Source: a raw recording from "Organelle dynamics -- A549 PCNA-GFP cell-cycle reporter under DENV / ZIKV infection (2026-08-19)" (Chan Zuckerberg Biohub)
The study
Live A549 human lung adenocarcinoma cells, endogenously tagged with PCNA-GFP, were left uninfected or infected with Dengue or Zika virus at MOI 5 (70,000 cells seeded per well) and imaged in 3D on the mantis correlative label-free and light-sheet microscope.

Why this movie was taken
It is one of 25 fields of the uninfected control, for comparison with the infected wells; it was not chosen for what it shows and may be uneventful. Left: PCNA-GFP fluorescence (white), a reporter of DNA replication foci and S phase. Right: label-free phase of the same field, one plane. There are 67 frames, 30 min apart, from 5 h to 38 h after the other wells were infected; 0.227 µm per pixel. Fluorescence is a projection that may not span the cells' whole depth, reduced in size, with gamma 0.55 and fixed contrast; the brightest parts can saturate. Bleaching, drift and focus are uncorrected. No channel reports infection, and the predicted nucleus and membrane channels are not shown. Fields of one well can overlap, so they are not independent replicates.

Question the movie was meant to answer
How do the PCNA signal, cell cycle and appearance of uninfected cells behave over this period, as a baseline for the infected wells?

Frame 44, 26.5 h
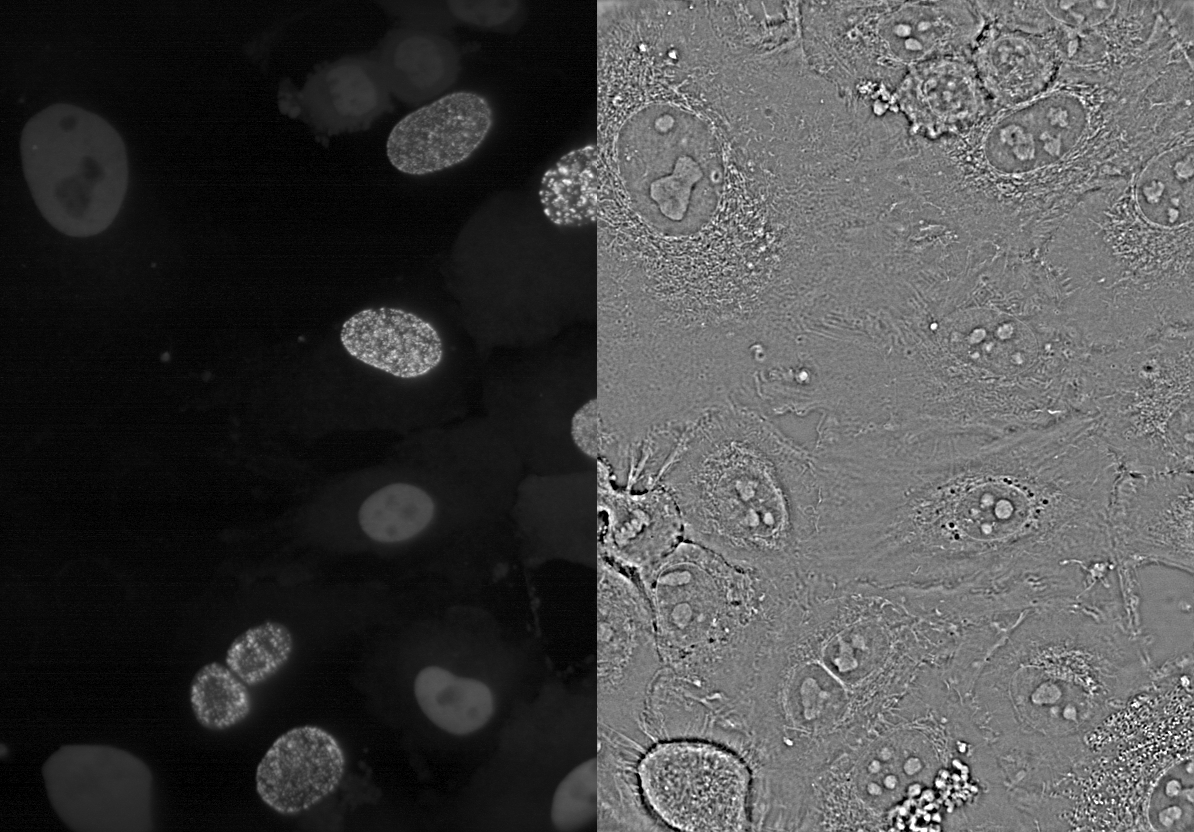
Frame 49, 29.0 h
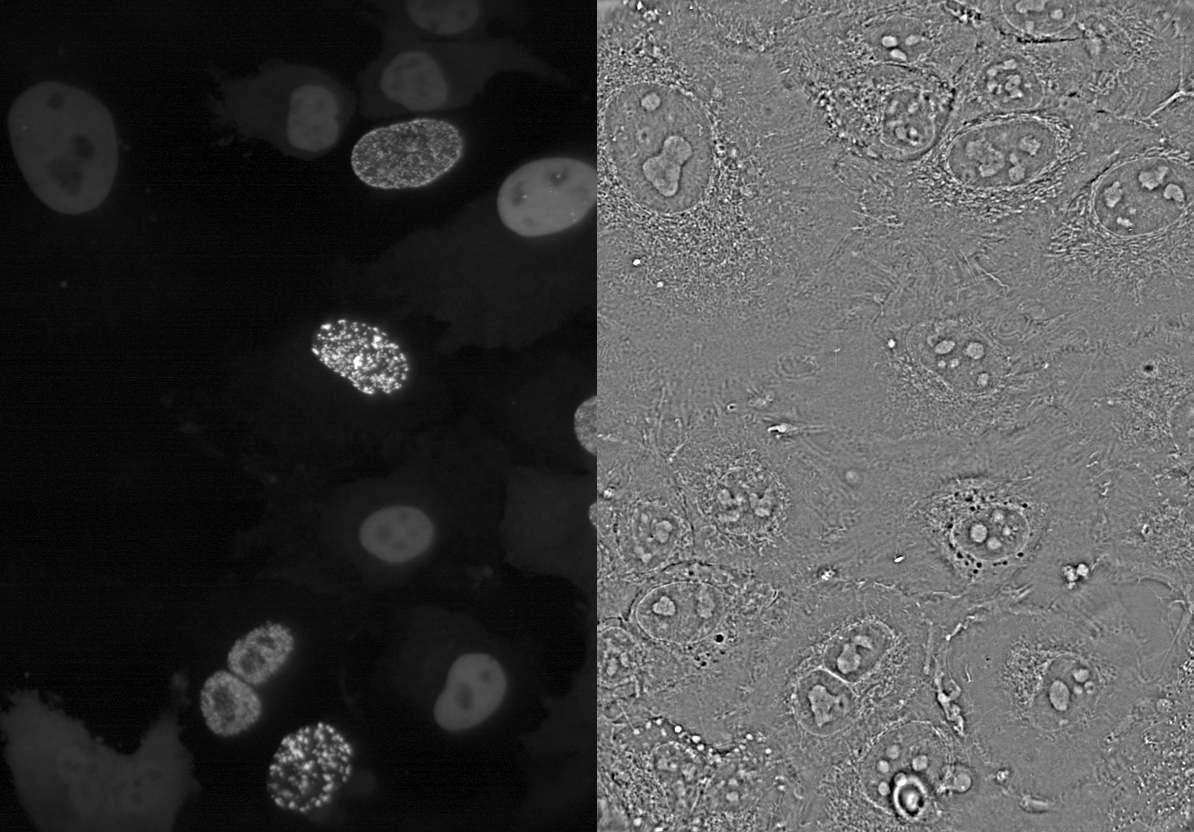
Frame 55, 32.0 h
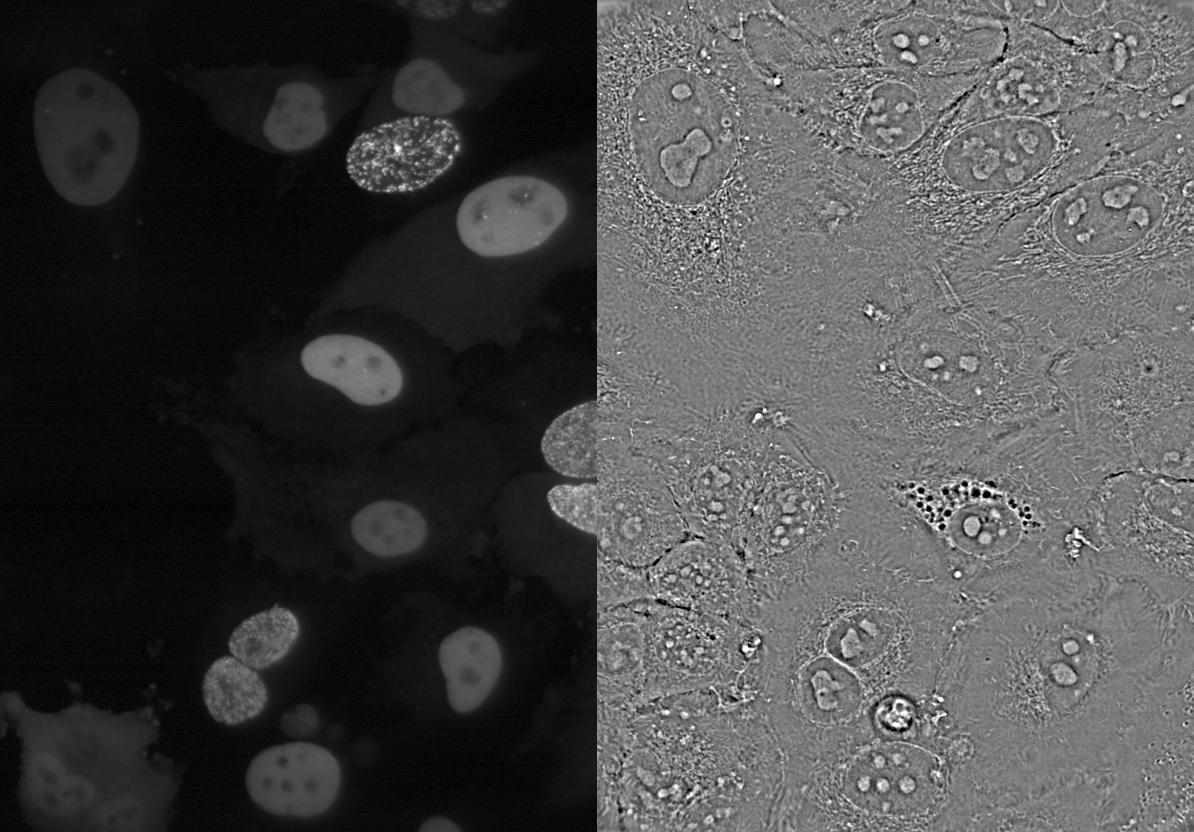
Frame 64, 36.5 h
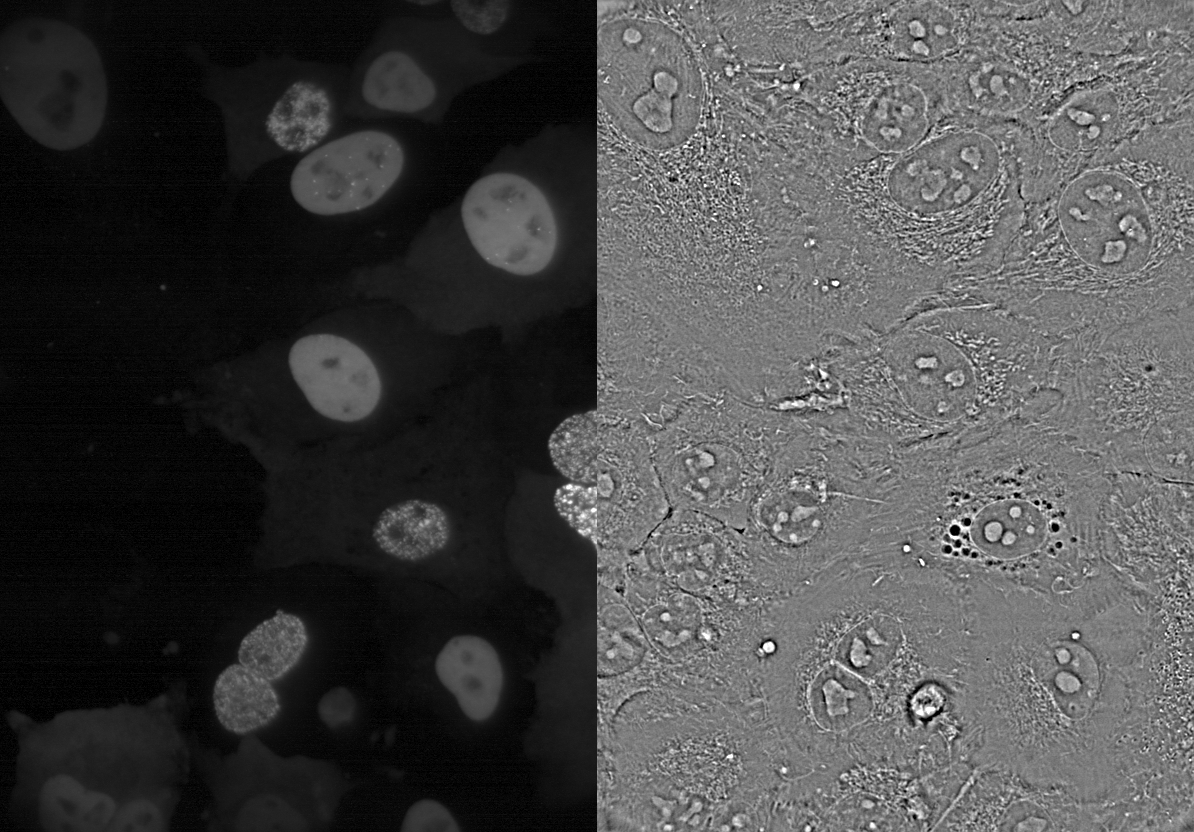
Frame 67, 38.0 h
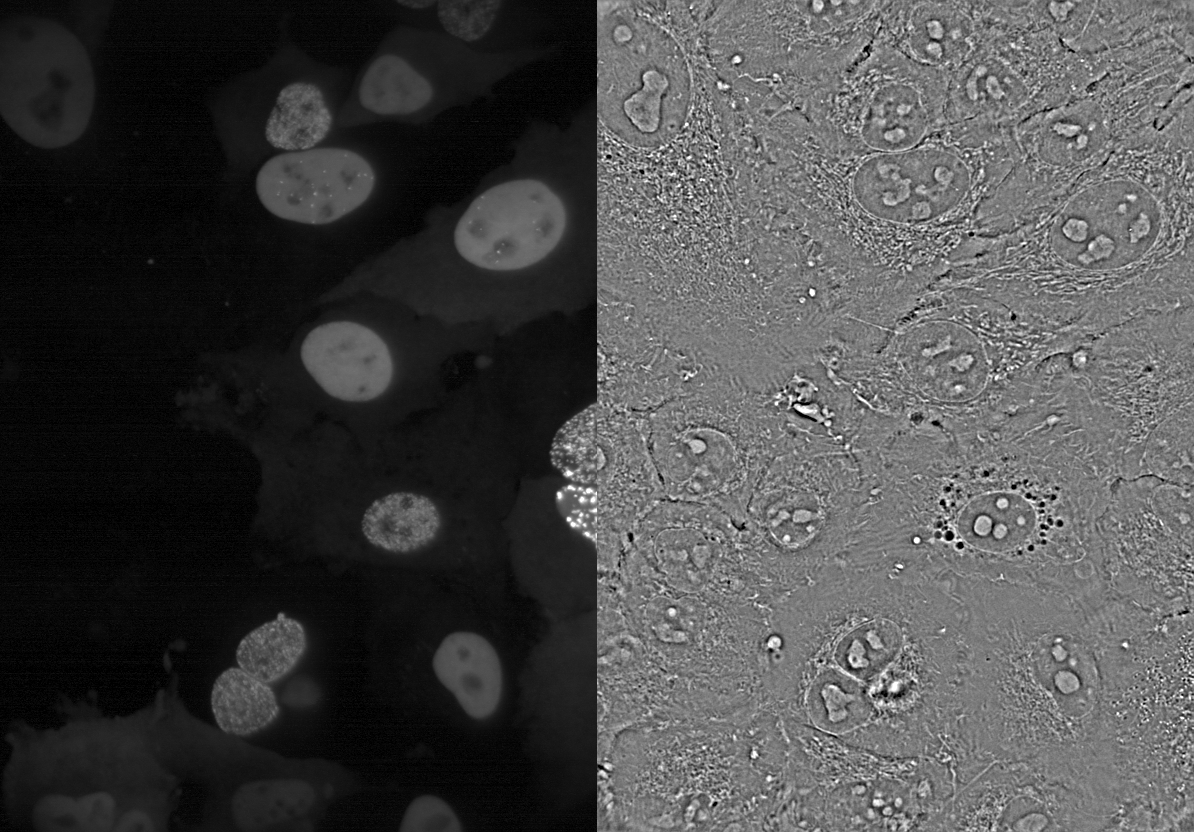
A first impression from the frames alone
G2 appears to lengthen in cells that finish S late in the recording. Seen: cells that lost their foci at 8.5-9.0, 22.5 and 24.5 h rounded up within about 2-3 h. The lower cell, done by 30.0 h, rounded after about 4.5 h. The right-edge cell (done 28.0 h) and elongated cell (done about 31 h) still have intact, bright, diffuse nuclei at 38.0 h. Inference: the delay falls on cells that spent their whole S phase under imaging, so cumulative light dose, crowding, medium depletion or unfinished replication could activate a G2 checkpoint. Larger or polyploid cells simply being slower is an alternative. A baseline that drifts with time would confound the comparison with infected wells, because a viral G2 delay could look the same.

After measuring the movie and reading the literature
No clear G2 slowdown across five control fields
In one field two of eight cells were still undivided 7 and 10 hours after finishing DNA copying late in the recording, but among 36 cells in four other fields of the same well the wait before division did not detectably lengthen with time.

A cell that has copied its DNA loses its bright replication foci, waits in G2 and then rounds up to divide. The first reader noted that this wait looked short early and long late in one field, and suggested that the recording was slowing the cells.

The sightings hold. Four cells that lost their foci between 8.5 and 24.5 h rounded up 2.0 to 3.0 h later. Of four later exits, one waited 4.5 h, two were undivided after 7 and 10 h, and one was followed only 3.5 h. With five divisions in eight cells the trend is not significant (p=0.09).

The general explanation did not repeat. In four other uninfected fields of the same well I measured 36 S exits, of which 31 divided on camera. Exit time did not predict the wait (HR 1.06 per SD, p=0.79); median waits were 3.5, 4.5 and 4.0 h for exits up to 18 h, at 18-26 h and at 26-33 h. A wait of 5.0 h followed an exit at 11.0 h and one of 7.0 h an exit at 21.5 h; two more long early waits (5.5 and 7.0 h) come from nuclei cut by the image edge. Waits of 1.0, 2.0 and 2.5 h followed exits at 36.0, 31.5 and 32.0 h. A uniform 2 h delay would have been seen with 89% power.

Some results point the other way. One of the four fields, B2_0043, leans towards longer late waits; one pooled model including the main movie gives z=-1.98 for exit time; and the right-edge cell exceeds every completed wait elsewhere. Delays under about 1.5 h, delays in a minority of cells, and stress constant from the start are not excluded. The projection could end S too early for foci outside its depth, so persistent dots may be very late S; focus drift was not measured.

The better account is ordinary variation: completed waits elsewhere average 4.0 h and span 1 to 7 h, and a few long ones fell late in this field. Published PCNA imaging in other human lines describes the same broad G2, uncoupled from S length (PMC6423720). Larger nuclei tended to wait longer, but this weakens when size is taken at S exit.

The cause of the right-edge cell's long wait is untested: DNA content and checkpoint markers were not imaged. For the study, a drift of 2 h or more shared by all cells is unlikely in these five fields of one well, but G2 is too variable to compare single fields.

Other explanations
1. Cumulative light dose, crowding or medium depletion lengthening G2 with time (about 12%). For: main-movie trend, B2_0043, pooled z=-1.98 in one model. Against: no trend over 36 exits elsewhere on the same schedule, with 89% simulated power for a uniform 2 h delay (65% for 1.5 h, 34% for 1 h). Not excluded: less than about 1.5 h, a delay in a minority of cells (not covered by that power), or stress constant from the start. S phase is long here (median 17 h, 14.5-26 h, 16 cells), cause unknown.

2. Unfinished replication or long S causing a G2 delay in general (about 5%). Against: S length vs G2 rho -0.40, p=0.20, n=12; residual dot number HR 0.84, z=-0.9; brightest dot HR 0.81, z=-1.0 (42 cells). For: dots in the right-edge cell for 10 h.

3. Effect local to this field (about 8%). Late exits here vs elsewhere: HR 0.17, z=-1.69, not significant.

4. Projection or focus (about 5%). The projection may not span the nucleus, so foci outside it would end S too early and lengthen apparent G2; persistent dots could be very late S rather than G2. It would need to affect late cells selectively; focus was not measured.

5. Individual arrest of the right-edge cell, large and possibly polyploid (about 25% for that cell; compatible with the main explanation). Untested.

6. Censoring: handled with Cox and KM.

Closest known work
Nearest: PMC6423720 (opened, passages): Chao et al. 2019, PCNA reporter time-lapse in RPE, U2OS and H9. G2 is highly variable between cells, durations are right-skewed (Erlang), S and G2 lengths are uncoupled, and prolonging S with aphidicolin left G2 unchanged. Same: broad G2, no positive S-G2 relation. Differs: not A549, and the passages read do not test recording time. What is left as new: only A549 numbers for this well and a null test against recording time.

PMC10659931 (opened, passages): enlarged RPE1 cells enter mitosis late or slip out of G2, with replication stress and p53 dependence. Same direction as the weak nuclear-size trend here. Differs: cells enlarged by a drug arrest.

PMC5464964 (opened, passages): endogenous mRuby-PCNA; loss of foci granularity marks S/G2. Supports the readout, not the time effect.

PMC9226383 (opened, but the searched words were not found; abstract only): replication continues through G2 under mild replication stress and an ATR block delays mitosis. A lead for residual dots only.

PMC10620154 and PMC12738901 (abstracts only): light dose prolongs mitosis or alters mitotic timing. Relevant to phototoxicity; neither abstract shows the pattern claimed here.

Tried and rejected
- Late vs early comparison across four more fields, with censoring: no effect.
- Residual PCNA dots, by number and by brightest dot, as predictor of G2: no effect.
- S length as predictor: no positive relation.
- Mean PCNA brightness: HR 0.62, p=0.02 pooled but p=0.13 without the main movie; completed cells rho 0.34, p=0.045; exploratory, not corrected for multiple tests.
- Rejected automatic exits: other2 t23 and other5 t9 (a neighbour's foci), other4 t4, t18 and t22 and other3 t16 (lobed, dying or multinucleate cells), other4 t1 (track lost at the edge).
- Kept but uncertain: other5 t1 and other4 t9 (nucleus cut by the edge at S exit), other5 t0 (few dots already at f11).
- Dengue movie: crowded with many dead or irregular cells; G2 not measured.

